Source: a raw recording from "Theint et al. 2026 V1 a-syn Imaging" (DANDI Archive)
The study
The authors inject alpha-synuclein pre-formed fibrils, which seed aggregates, or a control solution into primary visual cortex (V1) of Thy1-jRGECO1a mice, image them awake through a cranial window over the following months, and ask how cortical alpha-synuclein pathology affects spontaneous and visually evoked neuronal activity.

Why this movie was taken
It is one of many recordings, here spontaneous activity 2 months after injection in mouse 627, awake and head-fixed before a black screen, with no grating stimulus. The file does not say which injection this mouse got. Two-photon imaging of upper-layer V1; jRGECO1a brightens in neurons and their processes when they fire and does not report aggregates. Left: fluorescence. Right: same field, dF/F against each pixel's 30th percentile in the clip, 0% black to +69% white; faint flickering grain is photon noise. Pixels 1.1 µm. 150 frames over 0-59.6 s, about 0.4 s apart, each averaging 4 raw frames (10 Hz), so brief events are blurred. The clip is an excerpt (raw frames 179-778 of 3000), smoothed and rigidly aligned; motion in depth remains and bleaching is uncorrected. Contrast is specific to this movie; orientation may be rotated or mirrored.

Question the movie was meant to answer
Without a visual stimulus, which neurons in this field change in fluorescence, how often, and how are the changes distributed in space and time?

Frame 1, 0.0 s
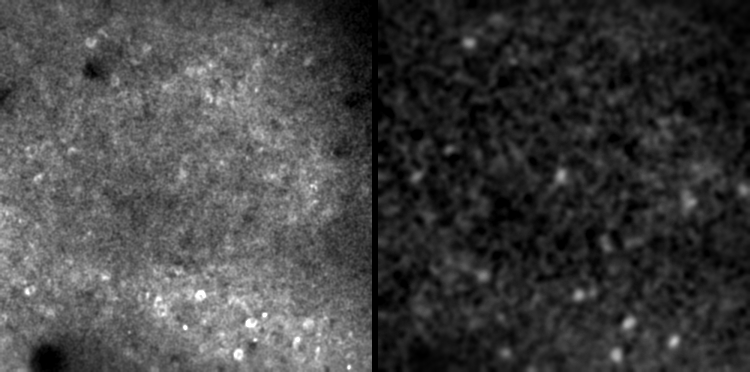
These are excitatory, mainly pyramidal neurons of upper-layer V1, embedded in a neuropil of dendrites and axons that also carries the Thy1-driven sensor. When a neuron fires, voltage-gated channels admit calcium, which binds jRGECO1a and brightens it within tens of milliseconds; the signal then decays over several hundred milliseconds or more, so a burst outlasts its spikes. Resolved somata are clearest along one edge of the field, several as rings because the sensor is largely excluded from the nucleus, while the rest is mostly diffuse neuropil. The dark gaps are probably blood vessels, which lack sensor and absorb light.

With only a black screen to look at, this awake cortex is driven by recurrent input, thalamus and behavioural state. The recording asks which cells fire, how often and whether together, since seeded alpha-synuclein might alter excitability or synapses; neither the injection nor any aggregates can be read from these images.

At the start, activity is sparse: roughly a dozen soma-sized spots sit above their own baselines, scattered but with several among the ring-shaped cells, while neuropil dF/F stays low. That argues against a field-wide synchronous event now, though one frame cannot show whether these calcium signals are rising or decaying.

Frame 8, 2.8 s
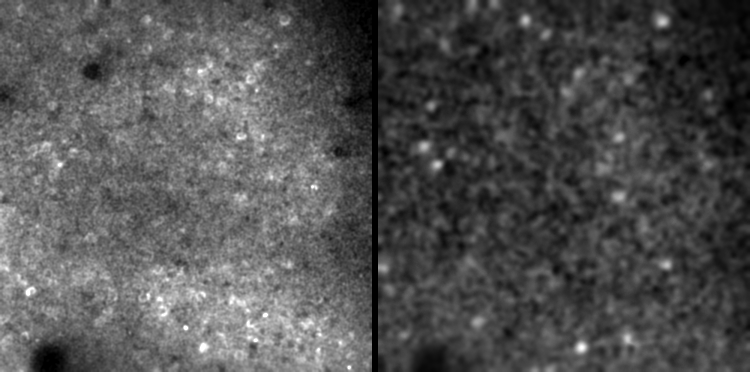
Firing passes from one small set of neurons to another rather than recruiting the field together. Most of the ring-shaped cells lit at the start fade within about 0.4 s, so those signals were already decaying, while the soma beside the small vessel stays raised until about 0.8 s. Other, scattered somata then brighten: one in mid-field peaks near 2.0 s and is much dimmer by 2.4 s, just as another further along peaks and then fades. These brief transients fit single spikes or short bursts followed by calcium extrusion and unbinding from jRGECO1a. One cell on the opposite side stays bright from about 1.6 to 2.0 s, perhaps from repeated firing.

By 2.8 s the neuropil also sits modestly higher over much of the field, while the large vessel stays dark. Many weakly active dendrites and axons, perhaps driven by a change in arousal, could explain this; a small shift in depth could too. No field-wide burst of somata accompanies it.

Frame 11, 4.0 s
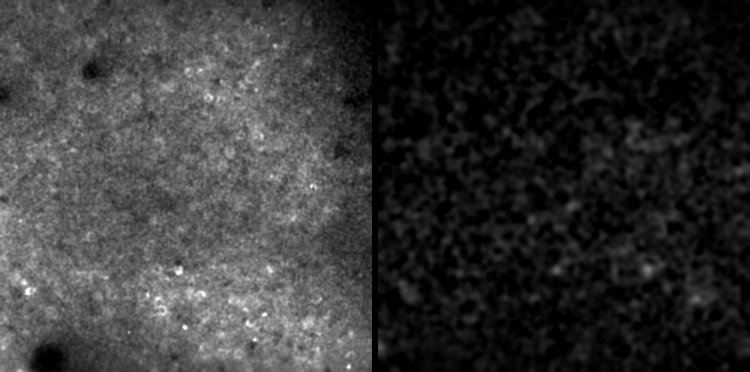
Activity in this patch of V1 falls to its quietest level so far. The somata active at 2.8 s fade at different rates: the brightest ring-band cell is weaker at 3.2 s, dimmer again at 3.6 s and at baseline by 4.0 s, a graded decline that fits calcium clearance, while a few different cells brighten at 3.2 s, including one in the half away from those rings. By 3.6 s few somata stand out, and at 4.0 s only about three dim ones do, in or near the ring-cell band. Active cells are still being replaced by others, with no shared burst.

The neuropil slips by 3.2 s, holds through 3.6 s, then drops nearly everywhere by 4.0 s. Reduced input to many dendrites and axons, followed by calcium clearance, could explain this, perhaps as arousal changes. Some faint resting rings fade or come into view, so a small depth shift is possible. However, the resting structure as a whole changes no more in this step than between other frames, and the active somata vanish along with the neuropil, which favours a real lull.

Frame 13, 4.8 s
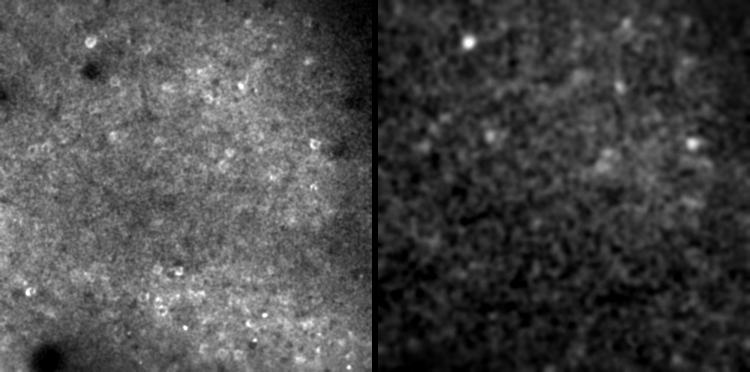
Activity returns abruptly, and this time on one side of the patch. The neuropil sinks still lower at 4.4 s, when only a few somata in the ring-cell band are lit. Within the next 0.4 s those fade and a different set brightens in the opposite half: strongly in the soma beside the small vessel, the same one active at the start, and in another near the far margin, with weaker signals in a mid-field pair and several others. Rises from near baseline within one averaged frame fit short bursts of spikes loading jRGECO1a with calcium.

The neuropil rises with them, by roughly 15-20% in that half but only 6-9% in the ring-cell band. Shared local or long-range input to these cells and their dendrites could produce such a regional pattern. Thin dark vessel-like lines become easier to see as the labelled tissue around them brightens, which need not mean that the tissue moved, although a small tilt could add to the rise. The vessel-side soma's ring is already faintly visible at 4.0-4.4 s and brightens in place, which favours real firing there.

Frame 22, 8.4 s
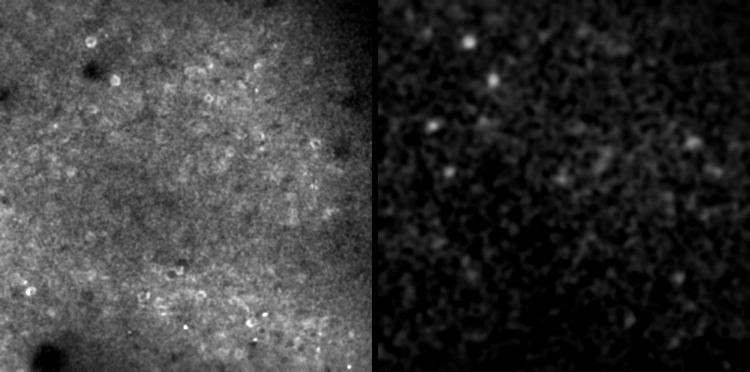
Firing becomes briefly clustered, then passes on through single cells. By 5.6 s three neighbouring somata in the half away from the ring-cell band are strongly raised over brightened neuropil. One is already fading at 6.0 s while the other two persist, and by 6.4 s all three are near baseline. Staggered decay fits separate bursts, probably sharing some local or long-range input. A different cell is then brightest at 6.4 s, followed by a soma bordering the ring-cell band, which is raised from 6.4 to 7.6 s, and the far-margin cell, active at 4.8 s, from 7.6 to 8.4 s.

Between 7.6 and 8.4 s the neuropil falls in two steps, and as it reaches its low the soma beside the small vessel, a neighbour across that vessel and two other cells brighten. Firing in these few cells while the neuropil sinks suggests that individual drive can outlast the shared input. The vessel-side soma's ring is faint from 5.6 to 7.6 s and clearer at 8.0 s before it lights up, so a little refocusing could add to its rise, but as a dim ring is what a silent cell looks like, repeated firing is the simpler reading for it and for the far-margin cell.

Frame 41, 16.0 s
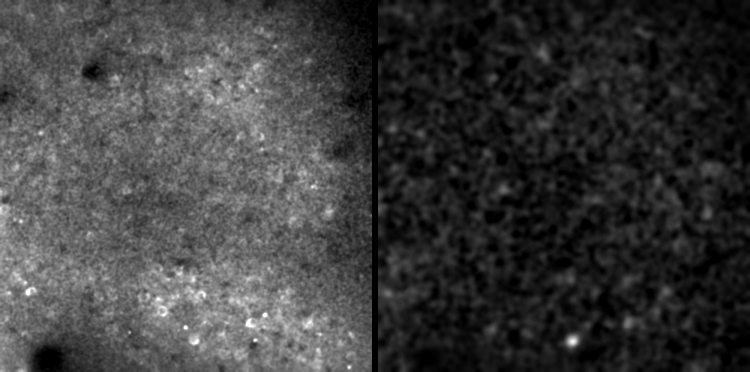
The patch passes through a broad active phase, falls briefly quiet, and is partly recruited again before firing thins out. By 9.6 s a strongly raised mid-field soma and several weaker ones stand above neuropil that has risen across most of the field. By 10.8 s those have faded and a largely different set is active: one very bright cell in the ring-cell band, several neighbours there and a few mid-field cells. Shared recurrent or arousal-related input probably raises excitability widely, while individual neurons cross threshold at different times.

By 12.4 s neuropil is at baseline and little more than one band cell is raised. Neuropil then climbs back by 14.0 s to its 10.8 s level with few somata, the strongest in mid-field. Another cell fires at 14.4 s, and at 15.2 s single somata light up in the band, mid-field and at the opposite margin, so firing is not confined to the ring band. At 16.0 s one band cell dominates. Two band cells repeat: one is raised at 9.6 and 13.6 s, and one near the large vessel at 11.2-11.6 and 13.2-13.6 s, each dark in between.

Thin vessel-like lines and one band ring stay visible from 10.8 s onward although neuropil falls, so a lasting depth shift alone explains that fall poorly.

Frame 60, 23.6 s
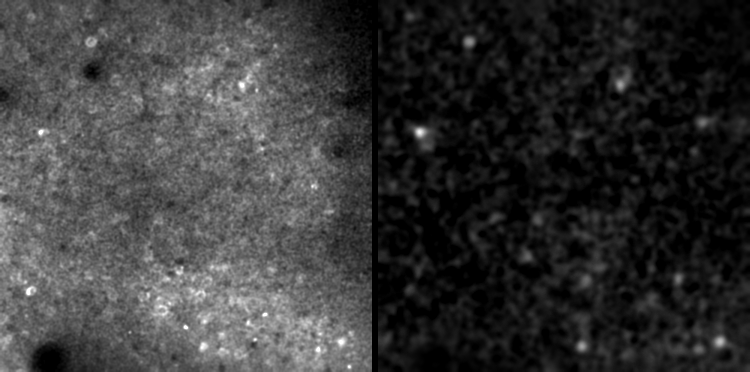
Sparse firing continues, broken by two brief returns of wider activity. Neuropil sits near baseline through 18.4 s while single ring-band cells take turns; one of them, strong at 17.6 s, is raised again at 18.4 s. Neuropil then recovers from 18.8 to 20.4 s. Mid-field cells are brightest at 19.2 s, and at 20.4 s the soma beside the small vessel and another in the same half brighten sharply with several weaker neighbours. By 21.2 s neuropil has collapsed and one band cell remains.

At 22.0 s a ring-band soma and a cell in the opposite half are very bright. By 22.4 s neuropil is raised most clearly in and beside the band, the band soma is fading and a few different cells are active. Shared recurrent or long-range input probably drives this regional rise, though a depth tilt could contribute. By 23.6 s neuropil is lower and a widely scattered set is active, including the soma beside the small vessel.

That soma is raised at 17.2, 20.4, 21.6 and 23.6 s, and its ring stays visible between the later bursts while its dF/F is low, so it probably fires repeatedly rather than simply moving into focus.

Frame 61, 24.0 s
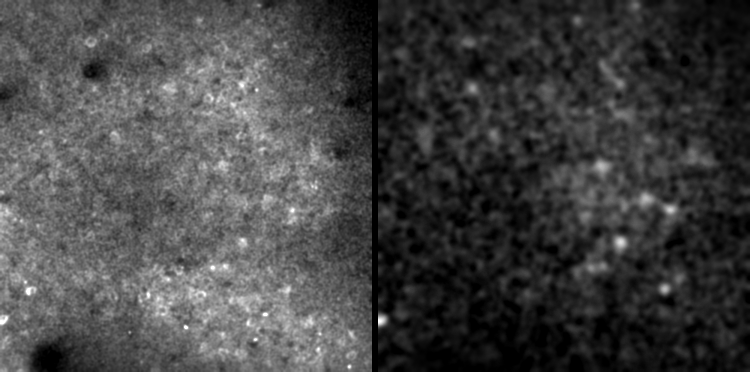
Firing jumps from scattered cells to a local cluster. Within 0.4 s the set active at 23.6 s falls to or near baseline, including the soma beside the small vessel. A different group brightens between mid-field and the ring-cell band: about four distinct somata, weaker signals nearby and one cell at the band's border. A separate, strongly raised cell appears at the field margin on the large vessel's side.

Neuropil rises modestly over much of the field but most clearly as a patch among these mid-field somata, while much of the ring-cell band stays low. Shared recurrent or long-range input arriving on overlapping dendrites probably brings these neighbours to threshold together, though 0.4 s averaging hides their firing order.

The ring beside the small vessel remains visible as its dF/F falls, favouring real decay there. Several spots elsewhere appear or vanish in the same step, so a depth shift or tilt may add to the change.

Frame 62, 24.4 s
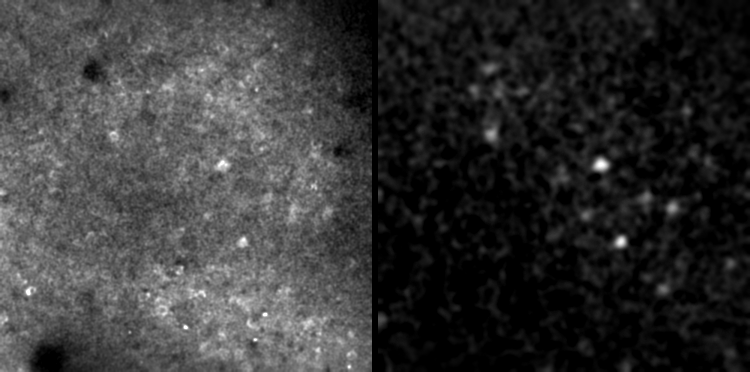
The shared activation narrows to a few neurons as its neuropil component collapses. Within 0.4 s the patch of raised neuropil among the mid-field somata falls almost to baseline, but one soma within it brightens strongly and another nearer the ring-cell band stays high. Two neighbours between mid-field and the band's border are already dimmer. The brightest cell probably fired additional spikes, loading jRGECO1a with more calcium, while its fading neighbours are clearing theirs. Cells that rose together therefore diverge quickly, as expected if common input only brings them near threshold and each cell's own drive sets its output.

A soma and a few weaker cells on the small vessel's side also brighten, so activity is not confined to the cluster. A few rings and small bright spots disappear in the same step, so a small depth shift is possible, but the resting structure as a whole changes no more than between other frames, and the neuropil fall is probably mostly a loss of shared drive. The bright cell at the margin on the large vessel's side also goes; it is cut by the field's edge, so its loss is weak evidence of decay.

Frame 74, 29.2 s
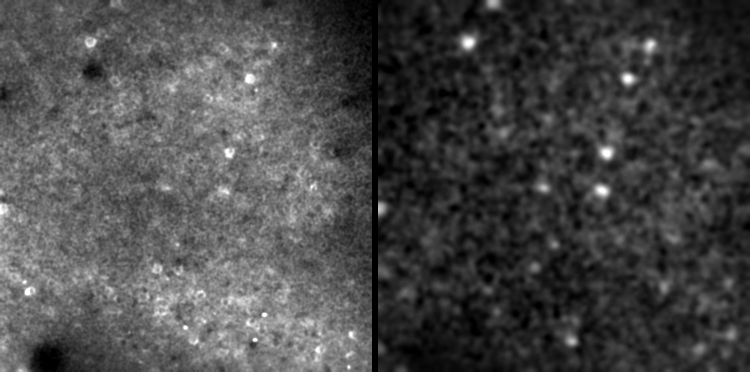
The patch passes from local firing through a near-silent pause to two separate activations, the second much broader. By 25.2 s the mid-field cluster has returned to baseline and neuropil has fallen sharply, leaving one soma beside the small vessel, another in that half and a weaker ring-band cell raised. A few different cells are active at 26.0 s with a brief neuropil recovery, but from 26.8 to 27.6 s almost no soma stands out. Several ring-band rings remain visible, so loss of focus alone explains this pause poorly; reduced shared drive is likely.

At 28.4 s neuropil rises mainly in the ring-band half, with one strong soma there. By 28.8 s both have faded and neuropil is back near baseline. Within the next 0.4 s neuropil rises across the whole field and a new set fires, mostly in mid-field and the opposite half. The dip between them suggests two successive recruitments by recurrent or arousal-related input rather than one spreading across the patch, although depth tilt may contribute. Across the small vessel from the cell active at 25.2 s, a ring faintly visible at 27.6 s is now strongly raised, favouring real firing.

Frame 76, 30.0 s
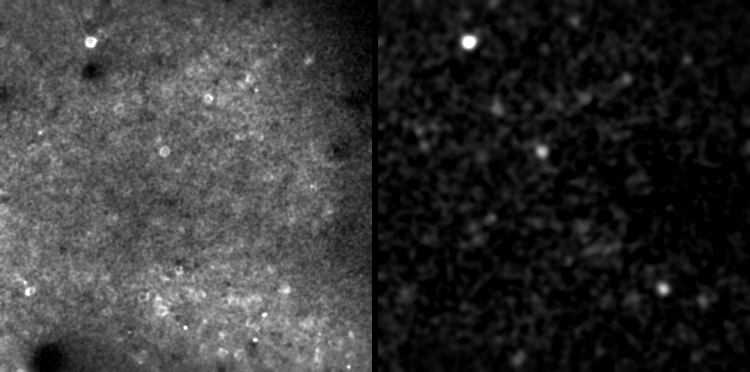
The broad activation breaks up, leaving a few neurons active. By 29.6 s the two strongest mid-field somata fall to or near baseline, while the cell beside the small vessel and another in the same half brighten further, probably from additional spikes loading jRGECO1a. By 30.0 s the second is only faintly raised, but the vessel-side soma stays strong as its surroundings dim, which favours repeated firing over slow clearance from one burst. In the ring-cell band, one soma rises from weak to clear over the interval while a close neighbour fades, so even neighbours fire at different times.

Neuropil slips slightly at first, then drops across most of the field by 30.0 s, most deeply on the side away from the small vessel. Waning shared drive is the likeliest cause. A newly raised mid-field cell appears with its ring as some other rings fade, so a small depth shift or tilt may add to that step and leaves this cell's firing uncertain, but the resting structure as a whole changes little.

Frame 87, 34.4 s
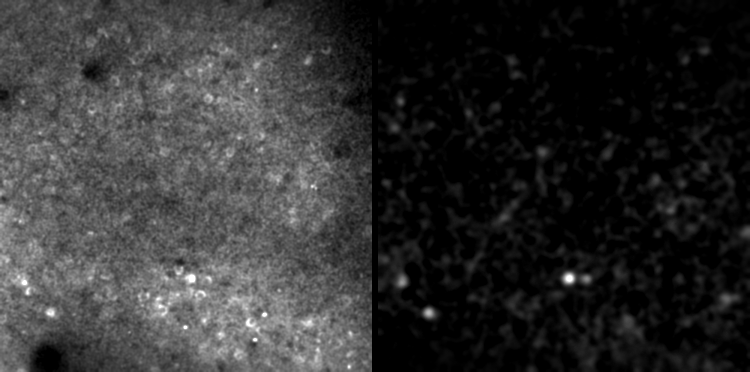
Firing drains almost completely out of the patch, then restarts in the ring-cell band. By 30.8 s the vessel-side soma, strong at 30.0 s, is near baseline with its ring still faintly visible, and a different mid-field cell is brightest, with a weaker one across the small vessel. Activity briefly rebounds at 31.2 s: neuropil rises, the vessel-side soma lights again, and a band cell and another mid-field cell are strong. All have fallen by 31.6 s, as expected for short bursts. The vessel-side soma's quick return shows that its dimming at 30.8 s was a pause in firing rather than a lasting loss of focus.

Neuropil then falls nearly everywhere by 32.0 s, leaving few clear somata. Several band rings stay visible through this step, favouring a real lull in shared drive.

Activity returns sparsely. One band soma is weakly raised at 32.8 and 33.6 s and has faded by 34.4 s with its ring still visible, while another is strong for a single frame at 33.2 s. A third rises from weak at 33.6 s to its peak at 34.0 s, probably by adding spikes, and is still strong at 34.4 s beside a weaker neighbour as a cell near the large vessel brightens. Neuropil recovers only slightly, so these cells fire without a broad activation.

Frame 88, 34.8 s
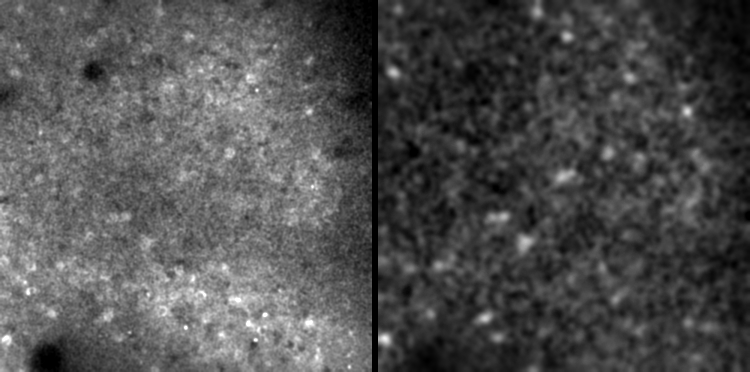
The patch switches from a few active ring-band cells to a raised signal almost everywhere, probably through a mixture of widespread input and tissue movement. Within 0.4 s neuropil dF/F climbs from near baseline across most of the field, while the large vessel stays dark, and about ten scattered somata stand modestly above it, including several in mid-field, others toward the far margins and a few near the large vessel. Recurrent or arousal-related drive could load many dendrites and axons with calcium and bring these cells to threshold.

The strong band soma from 34.4 s and its weaker neighbour, however, are lost in the same step, faster than jRGECO1a usually clears. Several rings vanish too, and small dark gaps appear in the band, so a depth shift probably both hides and exposes cells. One mid-field soma is a better candidate for real firing, because its ring is visible before and after its dF/F rises.

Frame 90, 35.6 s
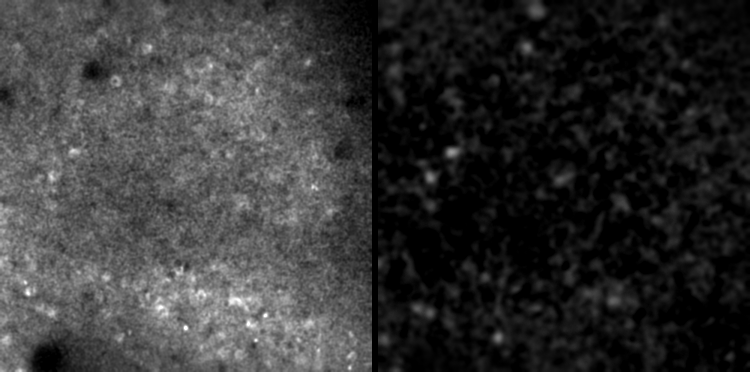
Recruitment of somata widens at first, then collapses. At 35.2 s about eighteen soma-sized spots stand above their surroundings, more than at any moment so far, although neuropil dF/F has already begun to slip across much of the field. Two neighbouring ring-band somata brighten strongly within a local patch of raised neuropil, a close mid-field pair stays raised, and several single cells light up elsewhere, including one in mid-field, one at the band's border and others on the small vessel's side. Bursts in cells sharing input, loading their somata and nearby processes with calcium, would fit this pattern. However, the resting structure still looks displaced from its appearance at 34.4 s, so part of this set may be cells newly brought into focus.

By 35.6 s neuropil is near baseline almost everywhere, and both pairs leave only faint traces. Part of the band pair's structure remains visible, so some real decay is likely. A ring beside the small vessel appears as other cells vanish, and the image structure shifts again in this step, so depth movement probably exaggerates the fall. Two somata on the small vessel's side are newly raised, but because they come into view in that same step, their firing is uncertain.

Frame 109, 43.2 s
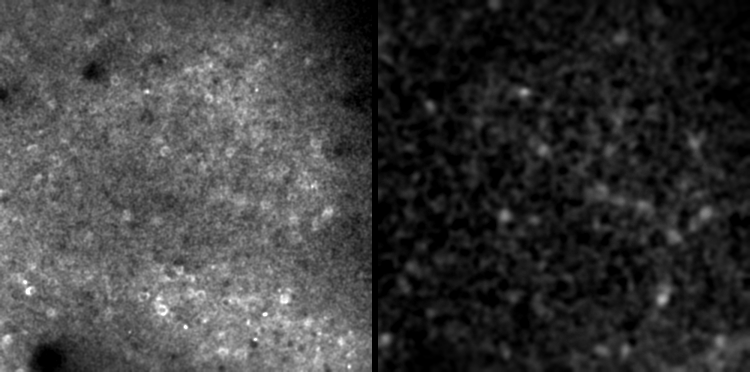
Firing alternates between brief, scattered recruitment and near silence. From 36.0 to 37.2 s neuropil recovers modestly as about ten somata are raised in each frame. They include a ring-band cell and a mid-field site that held only faint traces at 35.6 s, and a mid-field soma that stays raised from 36.0 to 38.0 s, far longer than one short burst.

Neuropil falls at 37.6 s in the same step as the resting structure returns to its appearance before 34.8 s, so the tissue has probably moved back in depth and the fall is part movement. The persistent mid-field soma keeps its signal through that step. One soma at the far margin is strong at 38.0 s, dips, and is strong again at 39.2-39.6 s, so it probably fires repeatedly. At 39.2 s a pair near the small vessel and a cell at the band's far end join it.

At 40.8 s about four neighbouring mid-field somata are active, two of which also lit together at 5.6 s, fitting overlapping or recurrent input. They are near baseline by 42.0 s. At 43.2 s weak neuropil returns with a different ring-band soma brightest and several dim mid-field cells.

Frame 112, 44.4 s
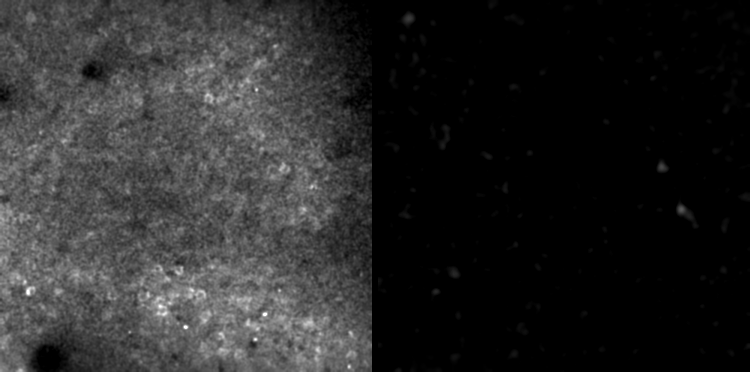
The patch empties of activity again, after one last brief round of firing. By 43.6 s the ring-band soma brightest at 43.2 s is near baseline, while a soma in the opposite half brightens strongly beside a weaker one and another rises in the band. One mid-field cell stays raised through both frames, and neuropil slips only slightly.

Neuropil then collapses almost everywhere by 44.0 s and is lower still at 44.4 s. The strong soma and the band cell each leave a faint trace at 44.0 s that disappears by 44.4 s, fitting calcium clearance after short bursts. Several band rings remain visible throughout, and the resting structure as a whole changes little, so falling shared drive is the likelier cause. Thin dark vessel-like lines seen in mid-field at 43.6 s become hard to see as the surrounding neuropil dims, which by itself does not show that the tissue moved.

At 44.4 s two neighbouring sites outside the band rise weakly. One coincides with a ring that has just come into view, so its firing is uncertain; the other's short tail could be a dendrite or an adjacent cell.

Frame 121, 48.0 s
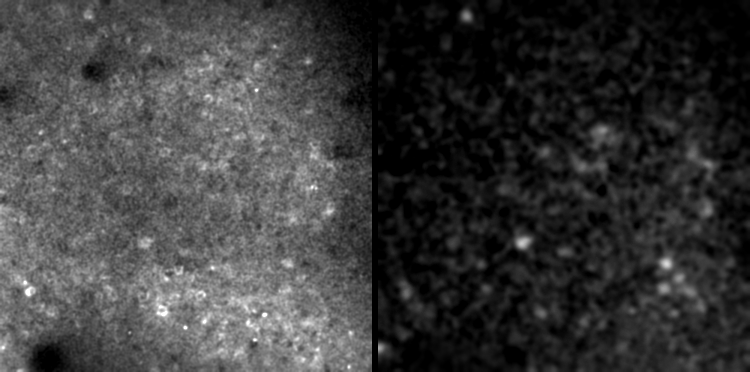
Sparse firing restarts and passes between cells, then gives way to a local group. By 45.6 s neuropil rises modestly across most of the field while one mid-field soma is strong and several scattered cells are weaker. That soma is at baseline by 46.4 s, when two others in the small vessel's half are brightest. Both are already weakly raised at 45.6 s. One stays raised in every frame through 46.8 s, so it probably fires more than once; the other dips at 46.0 s before its peak, and its ring persists at 46.8 s after most of its signal has gone, which favours real bursts in this pair. A different soma close to the longer-lasting cell then peaks at 47.2 s and is back near baseline by 47.6 s.

By 48.0 s neuropil has recovered, more in the half away from the large vessel. There, one soma faintly raised at 47.2 s brightens strongly beside at least two neighbours, while another cell at the band's border rises. Overlapping recurrent or long-range input probably recruits these neighbours. Band rings stay visible throughout, though changing focus could still modify the neuropil swings.

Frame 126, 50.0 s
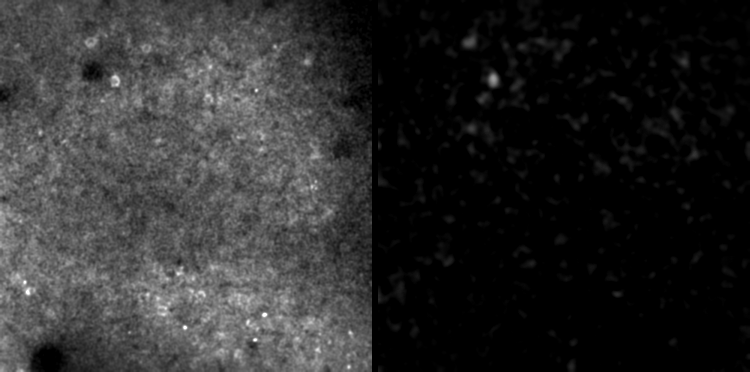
The local group fires to a peak, then activity moves elsewhere and drains from the patch. At 48.4 s the three neighbours first raised at 48.0 s all brighten sharply, probably with additional spikes, as neuropil rises across most of the field. Their growth at fixed positions over two frames favours real, shared recruitment. By 48.8 s one is lost while the other two are dimmer but still clear, and all three are near baseline by 49.2 s. Meanwhile, cells at the far margin beside a small dark gap brighten and persist through 49.2 s, when two adjacent somata at another margin join them.

Neuropil sinks first in the ring-cell band, then almost everywhere by 49.6 s. Waning shared drive fits the graded start, but several band rings fade with the abrupt step, so a depth shift probably exaggerates it. One of the two somata flanking the small vessel then stands nearly alone through 50.0 s. It is the cell raised at 25.2 s, not the one across the vessel that was strong at 30.0 s. Its ring is visible at 49.2 s with little dF/F, favouring real firing, although sharper focus could add to the rise.

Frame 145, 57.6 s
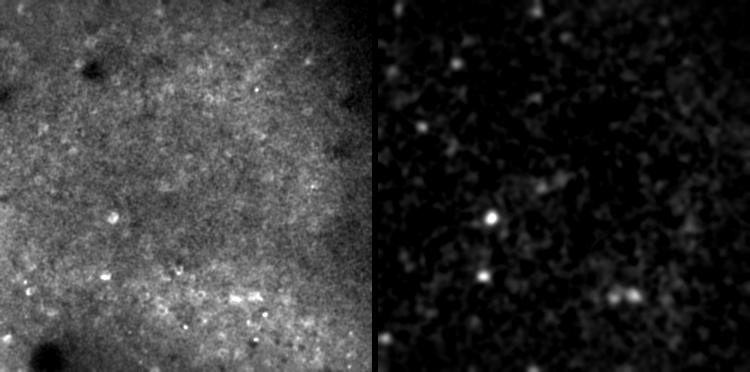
Firing flares briefly, falls to near silence, returns first in the neuropil and then recruits somata. At 50.8 s four well-separated somata are strong; by 51.2 s only one of them, in mid-field, still stands out. By 52.4 s it is lost, neuropil is modestly raised, and a different mid-field soma is brightest, with a weaker one in the ring-cell band. By 53.6 s almost nothing is active, although several band rings are distinct, favouring reduced shared drive over loss of focus alone.

At 55.2 s neuropil rises, mostly away from the band, with no strong soma, and within 0.4 s both somata flanking the small vessel light up together. Input that first raises calcium in dendrites or axons and then brings this pair to threshold would fit. The resting structure shifts at 56.0 s, so tissue movement follows. A soma near the large vessel fires at 56.4 s with neuropil low and fades by 57.6 s.

After a modest neuropil rise at 57.2 s, a mid-field cell, one at the band's border and a band pair brighten at 57.6 s. The same four were raised together at 35.2 s, when the tissue was also displaced, and the ring beside the small vessel has faded again. Either the group fires again, or a similar depth has come back into focus.

